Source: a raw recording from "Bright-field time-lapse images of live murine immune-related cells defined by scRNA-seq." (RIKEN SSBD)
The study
The depositors filmed single live mouse cells in bright field, then isolated each with an automated cell picker and profiled it by single-cell RNA sequencing, which gave its type. One set covers three cell lines (T cell, leukemia, hematopoietic progenitor), apparently imaged as a mixture (inferred from the file name); another covers primary blood cells.

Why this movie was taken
It is one of many recordings in a collection linking a cell's image to its sequencing-defined type, and was not chosen for any event. The filmed cell was assigned to the leukemia line; any other cell in view is of unknown type. No treatment or stimulus is recorded; medium, temperature and substrate are unknown. Single greyscale panel, transmitted light, 20x objective, one focal plane. Brightness is optical contrast and depends on focus; there is no reporter. 30 frames, 1 min apart, 0 to 29 min. The field is 32 x 32 µm, enlarged 4x from 100 x 100 pixels (0.08 µm per pixel as shown), so fine detail is limited. The crop appears re-centred on the cell in each frame (inferred), so travel across the dish cannot be read and neighbours or debris may shift.

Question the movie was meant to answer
What do the shape, outline and bright-field texture of this cell look like over 29 min, and do they change?

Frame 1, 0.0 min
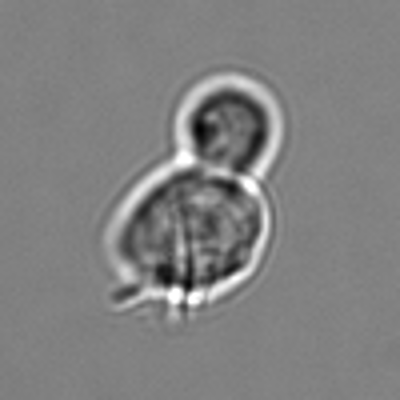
The system is a mouse leukemia-line cell, a blood-cell relative that normally grows in suspension. In such cells, a contractile actomyosin cortex beneath the membrane keeps the body rounded. Local actin assembly can push out protrusions, while weakening or detachment of the cortex lets pressure inflate smooth blebs. Leukocytes that polarise form a thin leading edge and a knob-like rear, the uropod; some human chronic lymphocytic leukemia cells do so spontaneously (PMC7010256). With no stimulus recorded, the movie asks how much this unlabelled cell reshapes itself in half an hour.

The main body is about 11–12 µm across and is not a relaxed sphere: its lower margin is flattened and angular, and a short process about 2 µm long projects from one corner. Its mottled interior is consistent with organelles and an uneven nucleus, but I cannot outline the nucleus. The sharp, continuous outline gives no sign of lysis.

A smoother, rounder body, roughly 6–7 µm across, is joined broadly to it. A bright boundary spans much of the contact, which suits a separate small cell. But other recordings of this line show crawling cells carrying a similar knob across an open neck, so a uropod-like rear is at least as plausible. The straight paired streak crossing the lower margin is probably a membrane fold; it continues outside the cell, so an optical effect is also possible.

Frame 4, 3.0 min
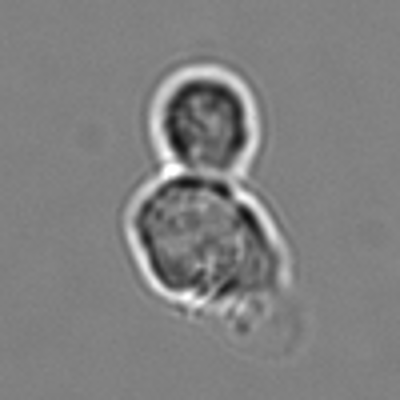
The large body is actively remodelling its cortex and has begun to crawl, building and dismantling protrusions within about a minute. Its short corner process gave way to a tapered, teardrop-like extension at 1 min; this was gone by 2 min, when a ruffled edge appeared near the small body. Measured against the faint, stationary background, the whole profile moved about 8 µm between 1 and 2 min in the direction the taper had pointed, so that taper was on the leading side rather than a trailing tail. By 3 min it has moved another 5 µm or so, and a faint sheet, roughly 5 µm long, has spread from the end away from the small body, with granules at its base. Its low contrast and smooth front suggest a thin lamellipodium, probably driven by branched actin, though a clear, out-of-focus bleb is possible.

The original straight streak has disappeared and differently oriented ridges came and went, favouring mobile membrane folds over a fixed fibre.

The small body stays round, similar in size and attached. Blebs usually retract within 1–2 min (PMC4632591), so an ordinary bleb is unlikely, but persistence does not separate a small adhering cell from a uropod-like rear. The boundary between the bodies blurred at 2 min, which leaves continuity possible.

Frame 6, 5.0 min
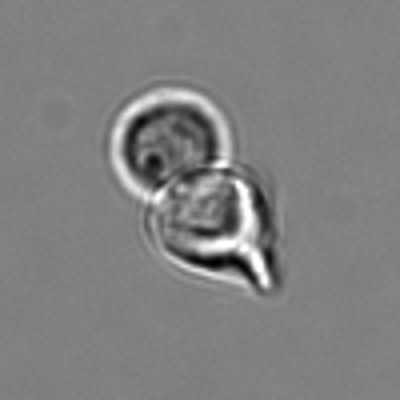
The large body has withdrawn its broad sheet and drawn that same end into a tapered tip, probably as actin assembly gives way to actomyosin contraction. By 4 min the sheet is gone and the body is a teardrop pointing away from the small round one. Against the stationary background the profile advanced about 5 µm from 3 to 4 min toward the former sheet, so this taper is a narrowed front, not a uropod or a trailing, stuck tail. The small round body trails behind. At 5 min the tip persists but has come back about 6 µm and the whole profile has shifted about 3 µm backward, so this advance is failing. Activity staying at this end since 3 min suggests brief polarity.

At 5 min strong ridges meet at the base of the taper, and a faint thin margin replaces much of the large body's halo. The small body keeps its halo, so whole-field defocus is unlikely. The profile has also lost about a fifth of its projected area in a minute, so the large body has probably tilted, folded or contracted rather than spread out.

The small body stays round and attached, despite the reshaping beside it. It looks slightly wider, with a dark spot near the contact, perhaps a vacuole or granule, but focus could contribute to both.

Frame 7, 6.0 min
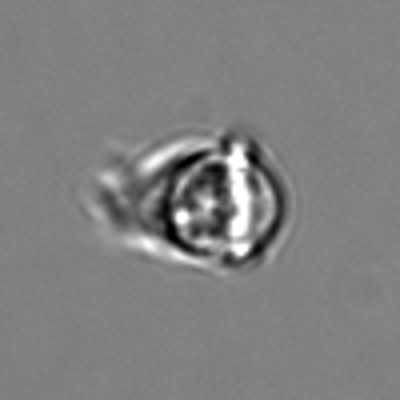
The system has pulled its failed front back and reversed: two side-by-side bodies have become one compact profile, a round body about 9–10 µm across with a blurred, tapered skirt extending some 6 µm to one side. The profile shifted about 6 µm in a minute, away from the old tip and back to where the small round body had been. Its projected area has fallen by roughly a quarter since 4 min, so the two bodies have probably stacked along the line of sight, as when a polarised cell tips upright; two adhering cells rolling over each other would look similar. Detachment of the small body is less likely, because the remaining profile sits where it was. Neither fusion nor engulfment is shown.

The blurred skirt is a new protrusion on a different side, or the old front folded round and lifted out of focus.

A bright spot in the round body could be the small body's earlier dark spot with its contrast reversed by a focal shift, which would favour stacking, but I cannot match them securely. A straight bright ridge now spans the round body and slightly overshoots its edges. It may be a steep membrane fold or the rim of the junction seen edge-on; with its abrupt appearance and overshoot, it is weak evidence for a metaphase plate.

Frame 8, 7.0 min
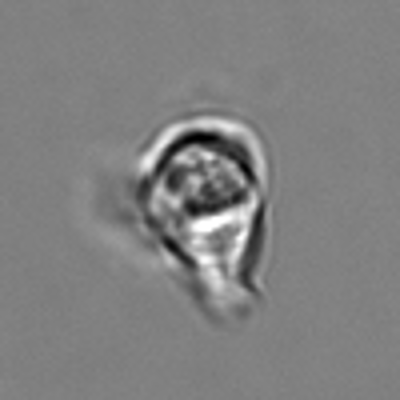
The system has changed direction again: its body is now pear-shaped, about 10 µm wide, and narrows into a blurred process roughly a quarter-turn away from the earlier skirt. Over this minute the profile travelled about 6 µm toward the skirt's side, where a very faint sheet remains. The skirt was therefore on the leading side, and the cell is probably following a thin, out-of-focus protrusion there while sending or leaving the new process to one side. Local actin assembly with cortical contraction elsewhere could do this; tilting also changes the profile. The process points across the direction of travel, so I cannot call it front or rear.

Granular contents fill the rounded end, probably nucleus and organelles, while the neck looks clearer. The bright ridge is now shorter, turned, and lies between these zones; this favours a fold or the edge of a junction and further weakens the metaphase-plate reading.

No separate round body is visible. The granular region, about 7 µm across, could be that body seen in a stack, but it lacks a complete outline of its own. The projected area is still well below that of the first five minutes, which fits bodies lying one above the other.

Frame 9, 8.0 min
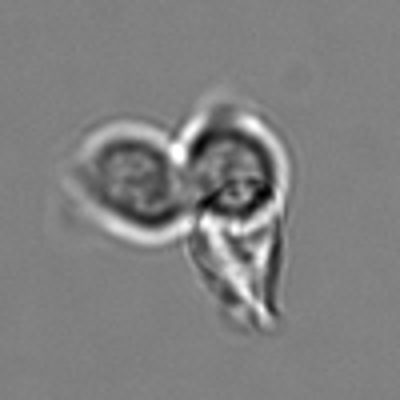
The profile has opened out again, probably as a stacked cell lies down and spreads: a rounded body with its own mottled contents, about 6 µm across inside its halo, now sits beside the granular end of the tailed part. Projected area has risen by about a third in the minute, back to its early value. The rounded body appears where the faint sheet lay, the side toward which the profile travelled in the previous minute. It may therefore be a new leading lobe filling with cytoplasm, or the small round body emerging from the stack. A second round outline, over the base of the tail, matches the lost body in size just as well, so the identity of each is open. The contact between the two rounded outlines has a sharp notch but a blurred middle, so continuity is possible; nothing before it resembles orderly cytokinesis.

The tail has kept its direction for a minute, with ridges converging on its tip about 8 µm away. This suggests membrane gathered into folds under tension between a contracting cortex and the tip. The dark-edged, lens-shaped zone at its base could be a fold, or overlap between two parts at different heights, so the round end and tail may not lie in one plane.

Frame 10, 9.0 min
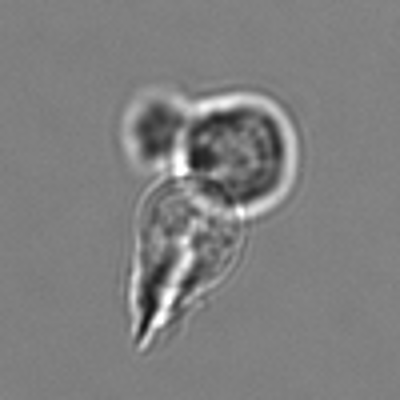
The system is now crawling fast, having moved about 10 µm in this minute, and shows a flattened part and a rounded part at different heights. The flat, tailed part is about 8 µm wide and 13 µm long, with granules through its broad end and a thin continuous margin narrowing to a pointed tip. Beside it is a rounded body about 8 µm across with a thick halo, and a lens-shaped overlap where their outlines cross suggests it rests partly on the flat part. This corrects my 7 min reading of granular end and tail as lying in one plane. The overlap fits either a second cell on top or a raised, rounded rear above a thin, spread front of the same cell; complete-looking outlines do not decide, because a neck out of the focal plane would be hidden.

The tail tip has been carried sideways with the rest and the tail has swung by roughly 40°, so it is not anchored. It keeps a ridge running to its tip, consistent with cortical tension gathering membrane into a lengthwise fold. The broad end has spread out or been uncovered.

A blurred lobe, about 4 µm across, sits beside the round body, probably at another height. It could be a large bleb, a shrinking lobe or a third small cell. The 8 min side body has no certain match.

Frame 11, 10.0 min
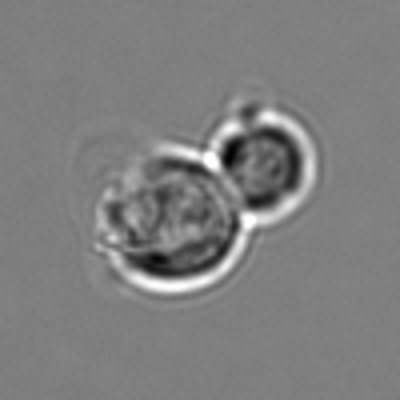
The cell has surged forward in the direction its tail pointed, about 13 µm in one minute, the fastest step so far. The tail was therefore not pulled back to the rear: the body has advanced to where its tip lay at 9 min and absorbed it, while the round body was carried along behind. The large body now measures about 11–12 µm across, with a thick halo along much of its edge where the margin had been thin, so the flat front has thickened as contents flowed into it, probably driven by contraction behind. The end away from the round body is frayed and ruffled, with a very faint sheet beyond it, consistent with renewed actin-driven spreading at the front.

The round body, about 6 µm inside its halo, has slid off the overlap into line behind. A nearly straight interface about 6 µm long, with notches at both ends, separates them. It could be a contact between two cells or the pinched base of a uropod-like rear; the trailing position suits the second. Its size and dark patch near the contact resemble the original small body, but it is smaller than the 9 min round body, so the match is tentative.

The blurred lobe is gone; a 2 µm knob on the rear body may be its shrunken remnant, favouring a retracting lobe or bleb.

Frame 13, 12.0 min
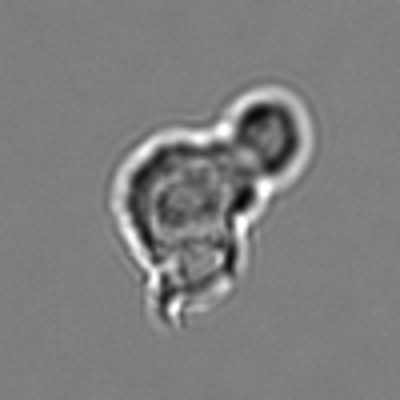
The cell kept crawling toward its ruffled end for another 9 µm to 11 min, then stopped almost completely to 12 min while it changed fronts. At 11 min the faint sheet at its far end still spread while a blunt, granular bulge began on the adjacent side. By 12 min the sheet is gone, that margin is smooth, and the bulge has become a ruffled process roughly 6–7 µm long with a forked tip. Probably actin assembly or a weakened cortex let the new site advance while contraction cleared the old one; the pause fits a cell between two fronts.

A granular zone about 6 µm across, with a pale rim, now sits behind the process. It is a candidate nucleus, though an overlapping fold could look similar.

The round body stays attached on the trailing side but appears narrower, and its knob vanished by 11 min, favouring a retracted bleb. The straight interface has blurred into a neck through which the interior looks continuous, although its flanking notches remain 5–6 µm apart. This favours a single cell with a uropod-like rear over two adhering cells, though tilt of a contact could blur it too. Fusion is not shown. A dark bulge beside the neck at 12 min may be a new bleb.

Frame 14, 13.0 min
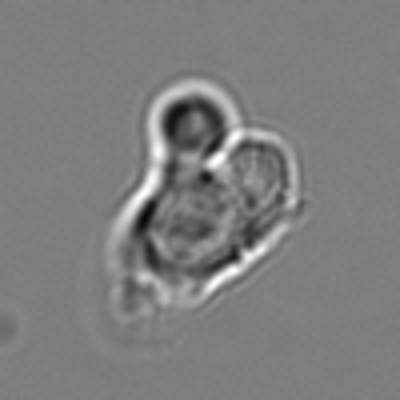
The cell has resumed crawling, about 8 µm in the minute toward its ruffled end, and has pushed out or uncovered a broad, rounded lobe, about 4–5 by 5–6 µm, beside its round rear. The lobe's position relative to the neck fits growth of the small dark bulge seen at 12 min, if the cell turned by about 50°. Its granular contents make a fresh, clear bleb unlikely; cytoplasm probably streamed into a weakly supported cortex. A third cell rolling into view is possible, although no complete boundary closes the lobe's base.

The margin running from this lobe is straight for roughly 10 µm, with parallel ridges just inside, consistent with cortex under tension. The forked process is no longer distinct; a ruffled end with a very faint sheet reaching 3–4 µm beyond it lies on the side the cell is travelling toward, so it is probably a working lamellipodium.

The granular zone keeps its size and pale rim through this reshaping, strengthening its case as the nucleus. The small body stays round and behind, but one flanking notch has smoothed away and the neck looks continuous, so a uropod-like rear of the same cell becomes more plausible.

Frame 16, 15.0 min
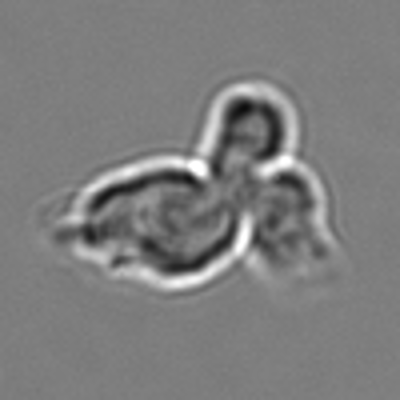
The cell has branched: it still moved about 9 µm toward its ruffled end to 14 min, then slowed to 2–3 µm as two arms spread apart in front of the round rear. At 14 min the side lobe flattened and its margin broke into fine beads, probably small blebs or ruffles on slackened cortex. By 15 min the beading is gone, which argues against progressive apoptotic blebbing, and a deep cleft separates the lobe from the main body. The lobe now has its own mottled contents and a frayed, thin end pointing away, as if pulling or spreading independently. All three lobes meet at a shared junction, and the cleft stops short of it, so one cell with two competing fronts and a uropod-like rear fits best; three adhering cells remain possible. Its one-sided form is poor evidence for cytokinesis.

The main body has lengthened to about 13 µm, with a new stub and faint sheet at its far end. Two fronts pulling in different directions would explain the loss of speed.

The contact with the round body sharpened at 14 min, then blurred into a narrow neck again. A line that appears and vanishes within a minute is probably set by tilt or folding, so it cannot by itself show that two cells meet.

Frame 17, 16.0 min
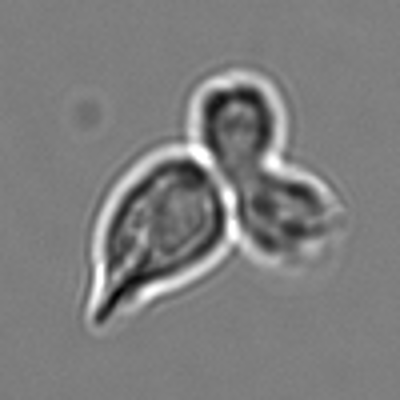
The branched cell has started to move again, about 9 µm in the minute, with both arms carried forward and the small round body trailing at the fork. The large arm is bounded from the others by a bright line about 7 µm long, while the round body and side lobe run into each other through a broad neck with no boundary. The line could mark two cells, a large one and a bent one about 15 µm long. But at 15 min the cleft between the arms stopped short of an open junction, so folding of the arms against each other, with their link out of the focal plane, would draw the same line. One cell with two fronts therefore remains possible, and the line does not rule it out.

The large arm has lost its faint sheet and stub and drawn into a 15 µm teardrop, its straight, dark tip about 6 µm long. That tip points forward and outward, so it is a narrowed front, probably membrane gathered by cortical contraction, not a trailing tail. The side lobe bears a faint sheet and also lies forward. The pale-rimmed oval, a possible nucleus, lies near the contact, with granules flanking it toward the tip.

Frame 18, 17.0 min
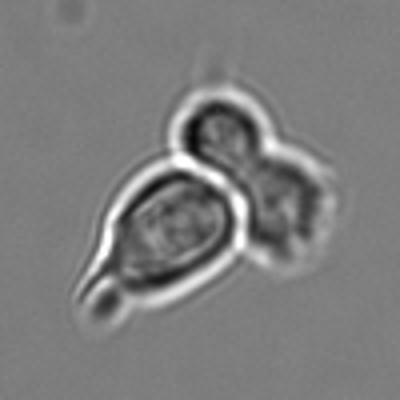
The cell keeps travelling, another 9 µm this minute, while the tip of its large arm is remodelled into an oval body about 12 µm long. The single straight tip has become a thin spike beside a rounded knob, whose dark core is roughly 2 µm across. The spike has moved forward about 7 µm with the cell, so it is not a strand stuck to the dish; the body has probably moved up into its narrow front as much as drawn it back. Pressure may have inflated the knob as a bleb where the folded membrane slackened, or the old tip may be curling out of focus.

The bright line beside the other arm is now about 8–9 µm long, bowing into it. It suits two adhering cells, or a tightly closed cleft between the arms of one. The round rear and side lobe still show no boundary across their neck. The lobe's ridged end is blunter, with a frayed margin, so its spreading front has probably partly withdrawn or folded. A very faint, out-of-focus process has appeared behind the round rear, on the side the cell has come from.

Granules now fill a wider pale-rimmed oval following the large arm's outline. A nucleus would not enlarge so fast, so this weakens my reading of that rim as nuclear: it may be an optical edge fringe.

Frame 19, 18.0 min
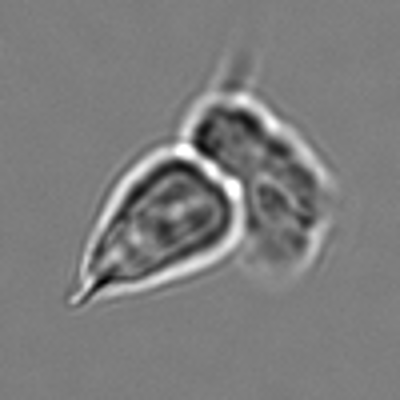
The cell has moved another 8 µm along its large arm's axis, smoothing away the arm's knob within a minute and restoring a single pointed tip, now a spike about 3 µm long. This fits a bleb reabsorbed as actomyosin rebuilt beneath it, though a curled tip could have straightened. The tip has kept its place opposite the contact since 16 min while advancing roughly 15 µm over the dish: the longest polarity so far, with this tip at the front and the small round body at the rear. Granules now reach its base, so contraction is probably not excluding contents from that end.

The other arm has straightened in line with the round rear: its outer notch has smoothed into a nearly straight margin about 9–10 µm long, with still no boundary across it. Its far end has blurred and lost halo, probably spreading or tilting. From the round rear, the faint, out-of-focus process has become clearer and reaches at least 3–4 µm, back toward ground the cell has just left. It is probably a retraction fibre or tether lifted off the dish, as expected behind a uropod.

The bright line between the arms has shortened to about 5 µm and become beaded, suggesting partial opening or tilt. The pale-rimmed oval, 3–4 µm long, in the other arm may be a vacuole or fold.

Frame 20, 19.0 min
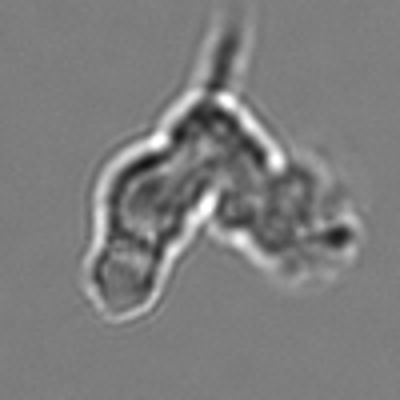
The cell has slowed to 3–4 µm in the minute, and its large arm has replaced the narrow tip with a blunt lobe, about 5 µm wide and 6 µm long, beyond a slight waist. The arm behind has narrowed, and the lobe is pale with a thin, smooth edge. Cortical contraction probably pushed cytoplasm into a weakened tip, as in a large bleb, though a thick actin-driven protrusion could look similar. The waist holds a dark, folded band that may be the old cortex or gathered membrane.

The other arm has swung outward and reopened a deep cleft. Its far end is frayed, with a faint sheet around a dark ridge, suggesting renewed ruffling: the cell now has two rival fronts diverging from one rear. The process behind that rear is darker and longer, reaching at least 5 µm to the crop edge, over the path the cell has followed. The margin tents toward it, consistent with a retraction fibre or tether under tension; a dish fibre is possible.

The bright line has vanished above the cleft, and the rear now opens into both arms without a boundary. The line that looked like a cell boundary at 16–18 min was therefore probably a closed cleft, and one branched cell becomes likelier than two adhering cells, though overlap could still hide a contact.

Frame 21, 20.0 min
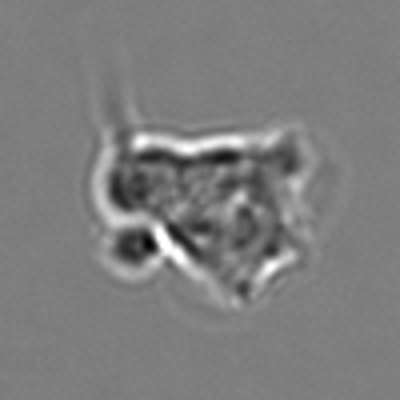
The cell has settled the contest between its two arms: the blunt one has been drawn back by more than 10 µm while the ruffled one advanced about 8 µm, leaving one compact body about 14 µm wide. Seen against the stationary background, the rear corner with its process hardly moved and the rest pivoted around it. Cells following one path commonly retract all but one protrusion; in dendritic cells, local actomyosin contraction does this (PMC7265309), and a similar mechanism is probable here. The deep cleft is gone and granules run across the middle without a boundary. Emptying of a whole arm in a minute is hard to explain if it were a separate cell, so a single branched cell is favoured, although folding of two cells over each other is not excluded.

A dark-cored knob, 3–4 µm across, sits against the rear on the side where the blunt arm lay. It is probably what is left of that arm; a new bleb or small separate body is possible.

The opposite side is frayed and angular, with ridged corners and a very faint sheet reaching about 3–4 µm beyond, consistent with actin-driven spreading at the surviving front. The long process still meets the rear but is fainter, and the margin no longer tents sharply toward it. The tether has probably slackened or left focus.

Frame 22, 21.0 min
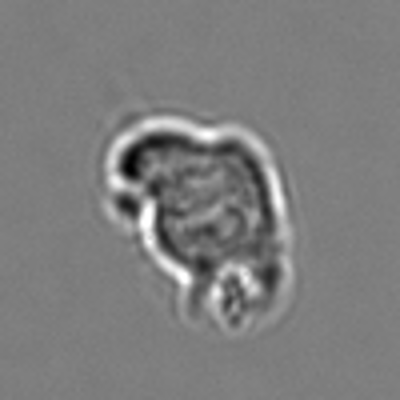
The cell has rounded into a smoother body and gathered its protrusions at one end, moving only about 2 µm as it does so. A thick, nearly continuous halo now wraps the formerly angular side, while a ruffled skirt about 9 µm wide reaches some 5 µm beyond the body. Cortical contraction probably rounded the flanks as actin assembly kept that end spreading: a rounded rear and an active front are being re-established after the branched phase. The bright-rimmed loop in the skirt, about 3 by 5 µm with a dark core, is probably a folded ruffle; a bleb or vacuole is possible.

The knob has shrunk to about 2–3 µm but still sits in the notch beneath the rounded end. Steady shrinkage favours the last of the retracting arm, or a bleb, over a separate small cell. The long process has essentially vanished, consistent with release or retraction of a rear tether, or lost focus.

No clear boundary divides the granular interior, which supports one folded cell; the shallow outer notch and curved internal bands could still mark overlap of two.

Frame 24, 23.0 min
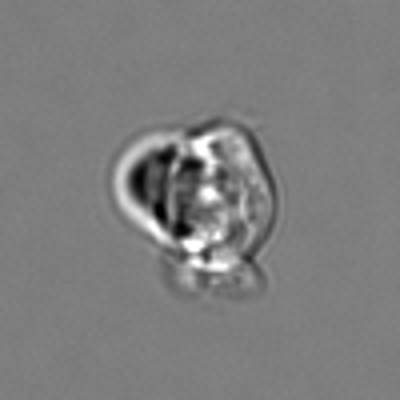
The cell first extended along its front–rear axis and then pulled together again. By 22 min it had moved about 6 µm toward its ruffled skirt, and a rounded rear lobe, about 6–7 µm across inside its halo, stood out from a granular body some 13 µm long. The skirt had gathered into a pointed tip, with a frayed corner on one flank. Deep notches made the junction clear, though no continuous boundary crossed it.

By 23 min the profile is compact again, about 13 µm wide, has lost about a quarter of its projected area, and has shifted roughly 5 µm back toward the rear. A faint, lobed skirt reaches roughly 3 µm out, probably renewed spreading. One side keeps a thick halo while the other has a thin, dark rim, so the parts probably lie at different heights, as at 6 min, when a failed advance also ended in a compact profile. Tipping upright or folding of one cell explains this, and the new internal line, about 7 µm long, would be the fold or overlap edge; two overlapping cells remain possible. The bright internal spots may be focusing by curved overlap rather than new vacuoles.

The small side knob was faint at 22 min and is now absent or hidden.

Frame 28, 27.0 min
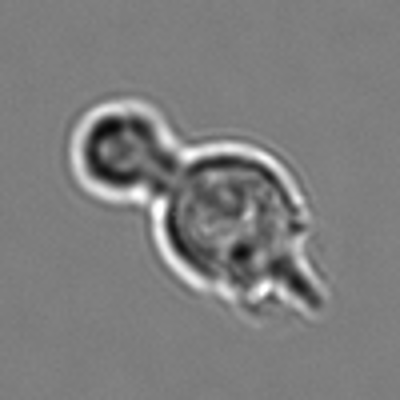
The system has unfolded into its clearest front–rear organisation yet, held for at least 3 min, but it is barely travelling: about 2 µm a minute to 25 min, and about 1 µm a minute after that. At 24 min a rounded, thick knob about 6 µm across sat behind a flat granular fan crossed by a ridge, with ruffles and a faint sheet beyond. Branched actin probably drove the spreading front while contractile cortex kept the rear round, as in the uropod of migrating leukocytes. The slow shift was toward the fan, but spreading without much advance suggests weak grip, or a rear that is not being released.

The outline stayed continuous as the fan lengthened and narrowed through 26 min, with no boundary across the neck, so one cell is clearly favoured. The round body seen since the start is probably this rear lobe, though an adhering cell remains possible.

By 27 min the fan has contracted into a thick-haloed body about 11 µm across, leaving a 4–5 µm spike, probably a retracting tip. The neck has tightened from roughly 5 to 2–3 µm. Unequal lobes and earlier ruffling make cytokinesis unlikely. A 5–6 µm ring in the body at 26 min is a candidate nucleus.

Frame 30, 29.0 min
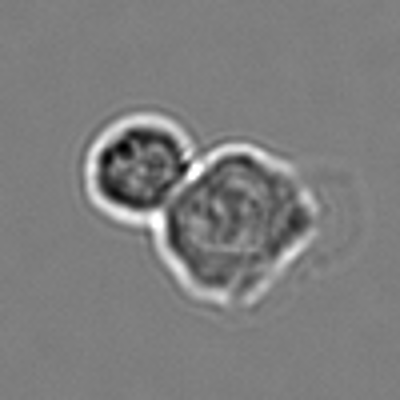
The cell ends the recording still remodelling but almost in place: it drew back about 3 µm by 28 min and moved about 1 µm after that, with spreading renewed at the end away from the small round body. The spike was gone by 28 min, replaced by a creased margin and a broad, faint sheet reaching about 3 µm out, consistent with tip retraction followed by branched-actin assembly. By 29 min this sheet had mostly withdrawn, while another reached 3–4 µm from an adjacent corner. The main body, about 12 µm across, is now angular, with a straight 8 µm edge suggesting cortical tension.

The neck was still open at 28 min, but a pale line about 5 µm long, dark-rimmed on both sides, now crosses it. Such lines have come and gone with tilt and folding before, so this one weakens but does not overturn the case for a single cell with a pinched, uropod-like rear; two adhering cells remain the alternative. The 7 µm round body now shows granules and dark spots, probably brought into focus by tilting.

Across the movie, shape and texture changed within minutes, without evident lysis. The cell crawled along a winding path of roughly 150 µm and ended about 75 µm from its start, usually with the round body behind.

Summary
The system is a leukemia-line cell that crawls like an amoeboid leukocyte, most likely a single cell with a round, uropod-like rear, though two adhering cells are not excluded. Actin assembly probably spreads thin sheets at the front, while actomyosin contraction withdraws losing protrusions, gathers membrane into ridges and keeps the rear round. Against the faint, stationary background it travelled about 150 µm along a winding path and ended about 75 µm away, at a mean of about 5 µm a minute, pausing and turning as its front changed.

At 0 min an 11–12 µm body carried a 6–7 µm round one. A sheet at 3 min narrowed to a tip by 4 min; that advance failed, and the profile compacted and reversed at 5–6 min. It reopened by 8 min with a ridged tail, then surged about 13 µm in the tail's direction by 10 min. After a pause at 11–12 min it branched, and three lobes stood out at 15 min. Both arms moved forward from 15 to 18 min, the round rear trailing a thin process. By 20 min one arm had been withdrawn and the other advanced. It compacted again at 23 min. A rounded rear and spreading fan dominated 24–26 min, with little travel. At 29 min a line again crossed the neck. No orderly division, fusion or lysis was seen.

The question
Shape and outline change strongly, and the movie answers that part clearly. The cell goes from two rounded bodies (0 min) to a ridged tail (8 min), three lobes (15 min), a branched form with a blunt lobe (19 min), a knob and fan (24–26 min) and back to two rounded bodies (29 min). Projected area dips by about a quarter at 6 and 23 min, when the cell probably folds or tips upright, and is largest when it branches. Texture is answered only partly: the interior stays mottled, while ridges, dark spots and pale rims come and go. Folding, overlap and focus could cause much of this, and no nucleus can be securely outlined. The bright boundaries at 0–1, 16–18 and 29 min suit two cells; the open necks at 11–12, 15, 19 and 24–28 min, and the arm that emptied at 19–20 min, suit one.

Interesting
1. The small round body is probably the rear of the same cell, not a partner. It lay on the trailing side in most of the larger steps, and two of three other recordings of this line show a similar knob. Confidence is moderate. Membrane and nuclear dyes with z-stacks would count cells; if two were picked together, doublet analysis of the sequencing might show it.

2. The cell chose between two fronts: arms diverging from 15 min were reduced to one by 20 min. In dendritic cells, microtubules and RhoA-driven contraction retract losing protrusions (PMC7265309). The choice is seen; the mechanism here is a guess. Microtubule, F-actin and myosin reporters, with ROCK inhibition, would test it.

3. A long process stood behind the round rear from 17 to 20 min, over ground the cell had just crossed, and had essentially vanished by 21 min. It is probably a retraction fibre or tether; another recording of this line shows similar rear processes. A dish fibre is possible. The uncropped recording, membrane dye and z-stacks would show where it ends.

